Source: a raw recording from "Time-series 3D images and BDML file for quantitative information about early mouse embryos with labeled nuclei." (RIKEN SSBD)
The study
Fifteen living ICR mouse embryos carrying fluorescent histone H2B (eleven H2B-mRFP1; four H2B-mCherry, imaged under different conditions) were imaged in 3D every 10 min for about 3.5 days from the pronuclear stage. The collection was made to develop a method for segmenting nuclei.

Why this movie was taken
It is one of the H2B-mRFP1 recordings, not chosen for any event. It shows one embryo (Jcl:MCH(ICR)) in culture, with no treatment recorded, in a single panel. Grey is H2B-mRFP1, marking chromatin: nuclei, mitotic chromosomes and polar-body chromatin. Cell outlines are unlabelled. Confocal fluorescence, 20x oil lens; the record lists IX71 and CV1000 microscopes without saying which was used here. There are 11 frames, 500 min (8 h 20 min) apart, from 0 h to 83 h 20 min after imaging began; times are inferred from file numbers, and time since fertilisation is unknown. Each frame is a maximum projection of 51 planes 1.75 µm apart, lightly smoothed and enlarged to 0.2 µm per pixel (field 112 x 111 µm). Nuclei at different depths can overlap, whole divisions can fall between frames, and single nuclei cannot be reliably followed. Contrast is fixed (gamma 0.55, brightest spots clipped), with no bleaching or drift correction.

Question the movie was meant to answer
How do the number, size, shape, brightness and arrangement of labelled nuclei compare from frame to frame, and how well can individual nuclei be told apart?

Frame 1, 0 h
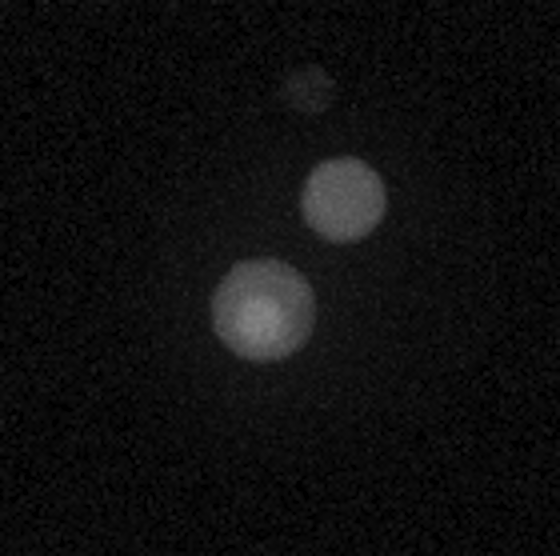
This is a mouse embryo at the start of preimplantation development. After fertilisation, the one-cell zygote keeps the maternal and paternal genomes in separate pronuclei. These replicate their DNA, move toward each other and enter the first mitosis without fusing into one nucleus. Cleavage then divides the egg's cytoplasm among ever smaller cells, and by about 3.5 days mouse embryos normally form a blastocyst. H2B-mRFP1 is built into nucleosomes, so it reports where chromatin is and how compact it is. The recording tests how well nuclei can be told apart as they multiply, shrink and crowd.

The embryo is now a zygote in interphase: two smooth, round pronuclei, about 21 and 17 µm across in projection, lie close together but separate, with diffuse chromatin and no condensed chromosomes. The larger is probably paternal and the smaller maternal, as is usual in mouse. The faint body of about 10 µm beyond the smaller one is probably polar-body chromatin, and its position on that side fits a maternal identity, though nothing here labels parental origin. The larger pronucleus also holds a patch about 9 µm across, roughly twice as bright as the chromatin around it. This is probably H2B-mRFP1 concentrated inside the pronucleus, perhaps in or around a nucleolus precursor body, since the larger pronucleus of two other zygotes in the dataset carries a similar patch. A second polar body at another depth is less likely, because it would have to outshine the pronucleus while the visible one is several times dimmer. How far the zygote is from mitosis cannot be read from this frame.

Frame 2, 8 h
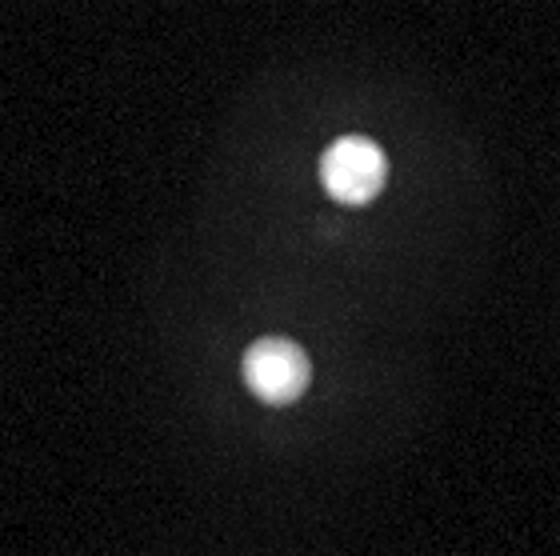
The zygote has almost certainly completed its first mitosis and become a two-cell embryo. Its two unequal pronuclei have given way to a matched pair of round, smooth-edged interphase nuclei, each about 14 µm across and about 43 µm apart, up from 27 µm. Pronuclei would normally draw together, so separation and equal size fit sister nuclei, each carrying both parental genomes. The division itself fell between frames.

Chromatin signal has risen steeply. Smaller nuclei concentrate H2B-mRFP1, but their total volume fell only about threefold while typical nuclear brightness rose about five- to sixfold, so the embryo has probably also made and imported more reporter.

Both nuclei contain rounded bright domains, several in one and a central one in the other. These may be heterochromatin or chromatin around nucleolus precursor bodies, or excess H2B within those bodies, and they resemble the bright pronuclear patch at 0 h. The faint smudge between the nuclei could be polar-body chromatin.

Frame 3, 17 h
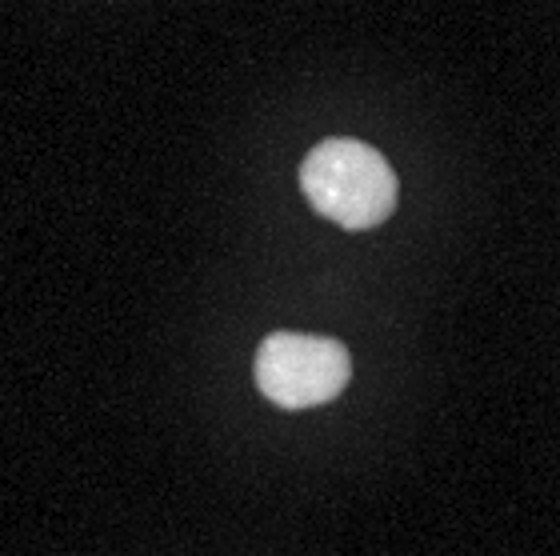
The embryo is still at the two-cell stage and its nuclei are growing in interphase. Each has swelled from a 14 µm sphere to roughly 20 by 16–19 µm, about doubling in volume if depth is similar. Protein import and chromatin decondensation probably drive this. DNA replication adds content, and in mouse it finishes early in this cell cycle, before a long G2. Staying at two nuclei fits that long cycle, with no sign of mitosis.

The large bright domains have gone, leaving nearly even, finely grained H2B-mRFP1 with two small foci in one nucleus, perhaps compact heterochromatin. Their loss favours a transient pool of H2B at nucleolus precursor bodies over lasting heterochromatin, though chromatin reorganisation could also explain it. Major zygotic genome activation normally occurs in this stage, but the marker does not report transcription.

Both nuclei are flattened on sides facing roughly toward each other, possibly shaped by the cytoskeleton or crowded cytoplasm; cell borders are unlabelled.

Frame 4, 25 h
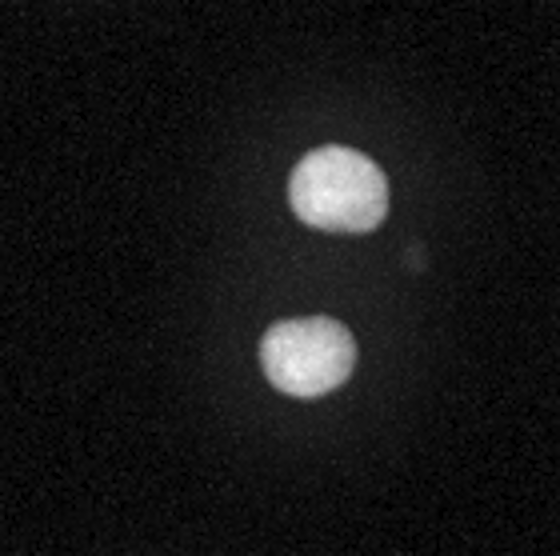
The two-cell embryo is still in interphase, and its nuclei have stopped growing. Both remain about 20 by 17–18 µm, so most of the swelling was over by 17 h. That plateau fits finished DNA replication and a long G2, in which mouse two-cell embryos normally spend most of this cycle, though H2B-mRFP1 does not mark cell-cycle phase. Two nuclei have now persisted for almost 17 h, still within the usual length of this cycle. A two-cell arrest would look the same here, and only a later division can rule it out.

Chromatin remains finely grained, with broad, slightly brighter patches replacing the two sharp foci, but it shows no prophase threads. The flattened facing sides have partly rounded out, so that shape was not fixed. The nuclei lie about 34 µm apart in projection, down from 38 µm; slight nuclear movement or embryo rotation could explain this.

A dim body about 6 µm across, to one side of the gap between the nuclei, is probably polar-body chromatin near the cleavage furrow.

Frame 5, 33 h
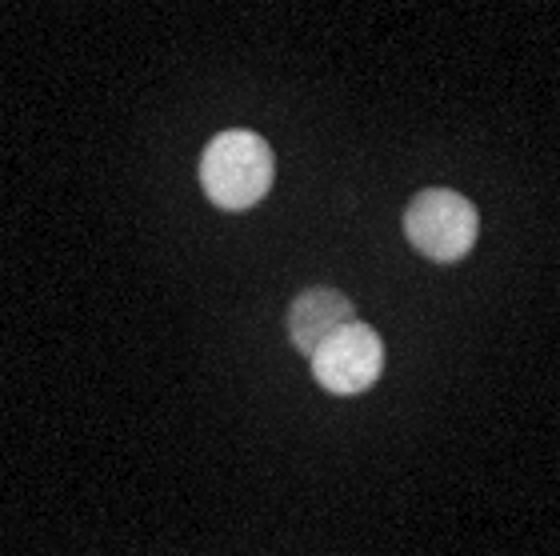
The embryo has divided again and is now at the four-cell stage, which rules out the two-cell arrest that remained possible at 25 h. Both blastomeres have almost certainly divided, though their mitoses and any lag between them fell between frames. The four nuclei are round and smooth-edged, with finely mottled H2B-mRFP1 and no condensed chromosomes, so all are in interphase.

Each nucleus is about 14–16 µm across, roughly half the earlier nuclear volume if depth is similar. Total nuclear volume has therefore changed little, as expected when cleavage shares cytoplasm and imported nuclear proteins between smaller cells.

Two nuclei overlap in projection, their centres only 9 µm apart, so they must lie at different depths. This non-planar arrangement fits the tetrahedral packing common in four-cell mouse embryos. The dimmer one is probably deeper and loses light to scattering, though lower reporter content is possible. Sister pairs cannot be assigned, and the polar-body chromatin is no longer clear.

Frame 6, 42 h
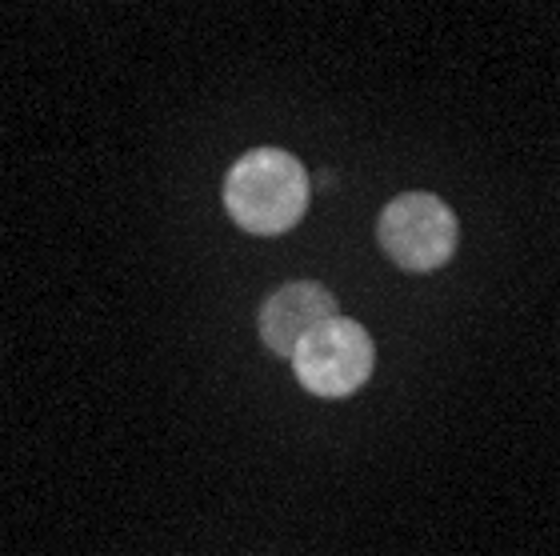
The embryo is still at the four-cell stage, with its nuclei growing through interphase. The four nuclei remain round and have widened from about 14–16 to 16–18 µm, roughly 1.25- to 1.5-fold in volume if depth is similar. Protein import probably drives this, as suggested in the two-cell embryo. Four nuclei after 8 h fit a four-cell cycle, which usually lasts about half a day in mouse.

H2B-mRFP1 has dimmed in the three brighter nuclei, probably through dilution as they swell, with bleaching or waning reporter supply also possible. Its pattern is now coarser. One nucleus has a chromatin-poor hole edged by bright foci, probably a nucleolus with heterochromatin gathered around it. Other nuclei carry patches that could be forming chromocentres, but none shows condensed chromosomes.

The outlying nuclei have moved closer together in projection, 42 to 31 µm apart for the upper two. Recentring within their cells or embryo rotation could explain this. The faint body beside one nucleus is probably polar-body chromatin.

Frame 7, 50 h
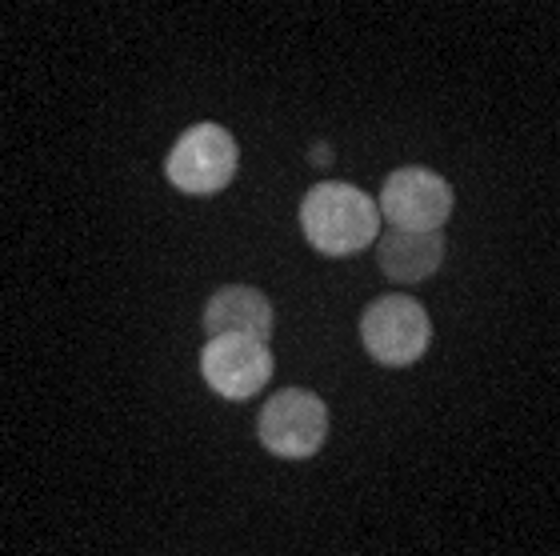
The embryo has divided again and reached the eight-cell stage, with all four blastomeres almost certainly having divided once. Eight nuclei are now distinguishable, all smooth-edged with no condensed chromosomes, so every one is in interphase. The mitoses fell between frames, so their order and synchrony are unknown.

Nuclei have shrunk from 16–18 to about 14–16 µm, a smaller drop than halving their volume would give. Total nuclear volume has probably risen by about a quarter. This fits measurements in other mouse embryos, where nuclei occupy a growing share of the cytoplasm as cleavage subdivides it [PMC4913252].

The large chromatin-poor hole is no longer seen, and H2B-mRFP1 is mostly finely mottled, with compact foci in a few nuclei. Mitosis probably dispersed the nucleoli, and perinucleolar heterochromatin may be reforming.

The nuclei now span about 56 µm between the farthest centres, up from 36 µm, and two overlapping pairs lie at different depths; overlap does not make them sisters. Compaction usually begins at this stage, but borders are unlabelled. The persistent 5–6 µm body is probably polar-body chromatin.

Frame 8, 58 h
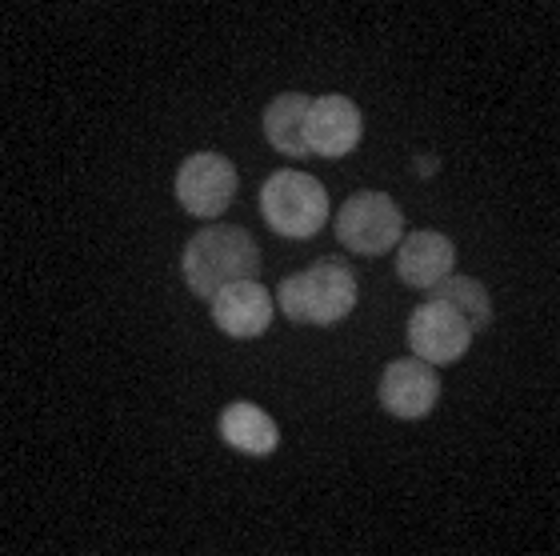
The embryo has moved through its fourth cleavage round and is at or near the 16-cell stage. At least 14 nuclei can be told apart, possibly 15 or 16, so six or more of the eight blastomeres have probably divided. All the nuclei have smooth edges and no visible chromosomes, so the mitoses again fell between frames. One dim nucleus about 15 µm across could be an undivided eight-cell nucleus or two deep nuclei overlapping.

Most nuclei have shrunk to about 12–14 µm, but by less than a halving of volume, so total nuclear volume has probably risen again, by about a fifth or more. Nuclei therefore still seem to be claiming a growing share of the embryo. Most are also dimmer; the larger total volume dilutes H2B-mRFP1 somewhat, and waning reporter supply or bleaching probably contributes. One bright outlying nucleus is a compact oval, about 13 by 9.5 µm. It may have recently left mitosis or be flattened near the surface. Another has a chromatin-poor centre, probably a nucleolus.

In mouse, this cleavage begins to separate inner from outer cells. The central overlapping cluster may include inner cells, but projection cannot establish that.

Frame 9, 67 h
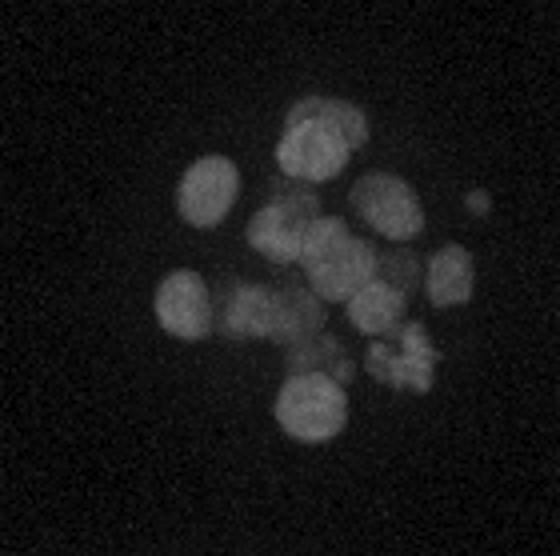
The embryo is now a morula of roughly 16 or more cells, with a blastomere caught in mitosis for the first time. About 17 chromatin bodies can be told apart, though overlap makes this approximate. Near the periphery, one has lost its smooth outline and become a jagged, C-shaped mass about 14 µm across with projecting arms. This fits prometaphase, when condensed chromosomes are freed from the nuclear envelope and captured by the spindle. Apoptotic fragmentation is less likely, because it usually leaves compact, rounded fragments. No other clear mitotic figure is visible, so divisions are not tightly synchronous; this one probably belongs to the fifth round.

Several outlying nuclei have become oval, about 9–12 by 12–14 µm, perhaps as outer cells flatten. More nuclei overlap centrally, consistent with inner cells, but projection cannot confirm position. H2B-mRFP1 is generally dimmer, and deep nuclei have blurred edges, probably from low reporter and scattering together. The small, probable polar-body chromatin lies outside the nuclear cluster.

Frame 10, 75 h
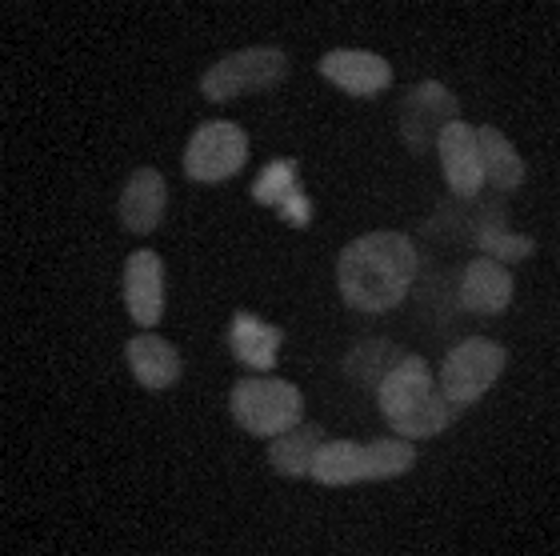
The morula has almost certainly become a blastocyst, with fluid opening a blastocoel inside it. The central cluster has given way to a ring of nuclei around a chromatin-poor space, and the nuclear span has grown from about 63 by 69 to 83 by 88 µm. In mouse, sealed outer cells pump sodium inward and water follows. Many rim nuclei are now elongated along the surface, some about 8 by 15 µm, as expected in stretched trophectoderm. Rounder nuclei projecting inside the ring may be outer nuclei seen face-on.

Dim, deep nuclei gather on the more crowded side, perhaps the inner cell mass, but nothing here marks lineage.

About 25 chromatin bodies can be told apart, so the fifth round is probably under way. Two bright, jagged, compact masses fit prometaphase or metaphase; dying cells are less likely. One large round nucleus has a chromatin-poor centre, probably a nucleolus. Polar-body chromatin is no longer clear.

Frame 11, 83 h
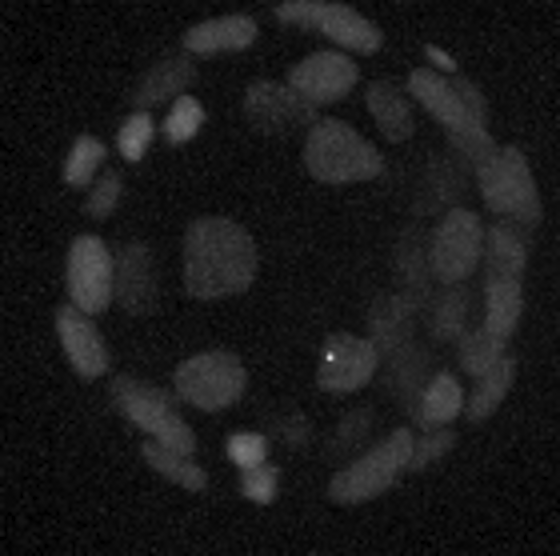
The blastocyst is expanding as its cells keep dividing. Its nuclear ring now spans at least 97 by 101 µm, reaching the field edge, up from 83 by 88 µm, and still surrounds a chromatin-poor space. That growth supports the blastocoel reading at 75 h; continued fluid pumping, known from other blastocysts, probably drives it.

Rim nuclei are mostly elongated along the surface, while those inside the ring look broad, up to about 15 by 16 µm. They are probably the same disc-shaped trophectoderm nuclei seen edge-on and face-on. Dim, overlapping nuclei still crowd one side, strengthening but not proving an inner cell mass there.

About 40 to 45 chromatin bodies can be told apart, up from 25, so the fifth round is probably mostly complete and the sixth may have begun. Two bright pairs of compact bodies, about 6–9 µm across, are probably newly separated sisters. A fifth compact body, slightly dimmer, lies in line with one pair and has a faint small body beside it; these may be a third pair at differing depths, so two or three cells have probably just divided. Dying cells could also look compact, but the near-equal partners favour division. No earlier mitotic phase is visible. The thin body outside the rim may be polar-body chromatin or a flattened nucleus.

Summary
Preimplantation development divides one large egg into many small cells, then sorts them into a fluid-filled blastocyst. The embryo began as a zygote with two separate pronuclei (0 h) and was at the two-cell stage by 8 h. It stayed there through 25 h, its nuclei roughly doubling in volume by 17 h and then plateauing, which fits a long G2. It reached four cells by 33 h, eight by 50 h and about 16 by 58 h. Nuclei became smaller over successive divisions but regrew within the two- and four-cell interphases, probably through protein import and chromatin decondensation.

At 67 h one blastomere of the morula was probably in prometaphase while the other nuclei were in interphase. By 75 h nuclei ringed a chromatin-poor space, almost certainly a blastocoel. By 83 h the ring reached about 100 µm and held 40 to 45 chromatin bodies. Elongated rim nuclei probably belong to trophectoderm, and the crowded side may contain the inner cell mass. Fluid and lineage were unlabelled.

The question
The movie answers this partly. Nuclei are easily told apart from 0 to 42 h, despite one overlapping pair at four cells, and eight can still be counted at 50 h. From 58 h counts become approximate: at least 14, then about 17 (67 h), 25 (75 h) and 40 to 45 (83 h). Typical nuclei shrink from 17–21 µm pronuclei to 12–14 µm at 58 h, and by 83 h range from elongated rim shapes to broad discs. H2B-mRFP1 rises steeply by 8 h, then generally dims from 42 h. Arrangement changes from cluster to ring between 67 and 75 h. Projection limits late separation; the original z-stacks might resolve more.

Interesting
1. Both nuclei had large bright chromatin domains at 8 h that were gone by 17 h. Histone may collect transiently at nucleolus precursor bodies before chromatin reorganises; a bright patch in the larger pronucleus at 0 h, also present in two other zygotes of the dataset, may be the same thing. The loss is clear, its cause uncertain. Co-imaging nucleolar and H3K9me3 markers, with DNA dye, would separate histone pooling from heterochromatin.

2. Total nuclear volume was similar in late two-cell and early four-cell nuclei, then rose: about 1.4-fold within the four-cell stage, by about a quarter from 42 to 50 h, and by about a fifth or more by 58 h. A rising nuclear share of the cytoplasm is known in mouse embryos, where import rates were similar from two to eight cells [PMC4913252], so faster import alone may not explain it. The trend is fairly clear, its size less so, because volumes come from projected widths and cell-cycle phases differ. Segmented 3D volumes with a membrane marker would test this.

3. At 83 h two bright, compact pairs, and perhaps a third, lay near the rim, away from the crowded side. Trophectoderm opposite the inner cell mass may still be dividing. They are probably recent sisters, but their lineage is a guess. The 10-min stacks could confirm division, and CDX2 and SOX2 staining could place them.

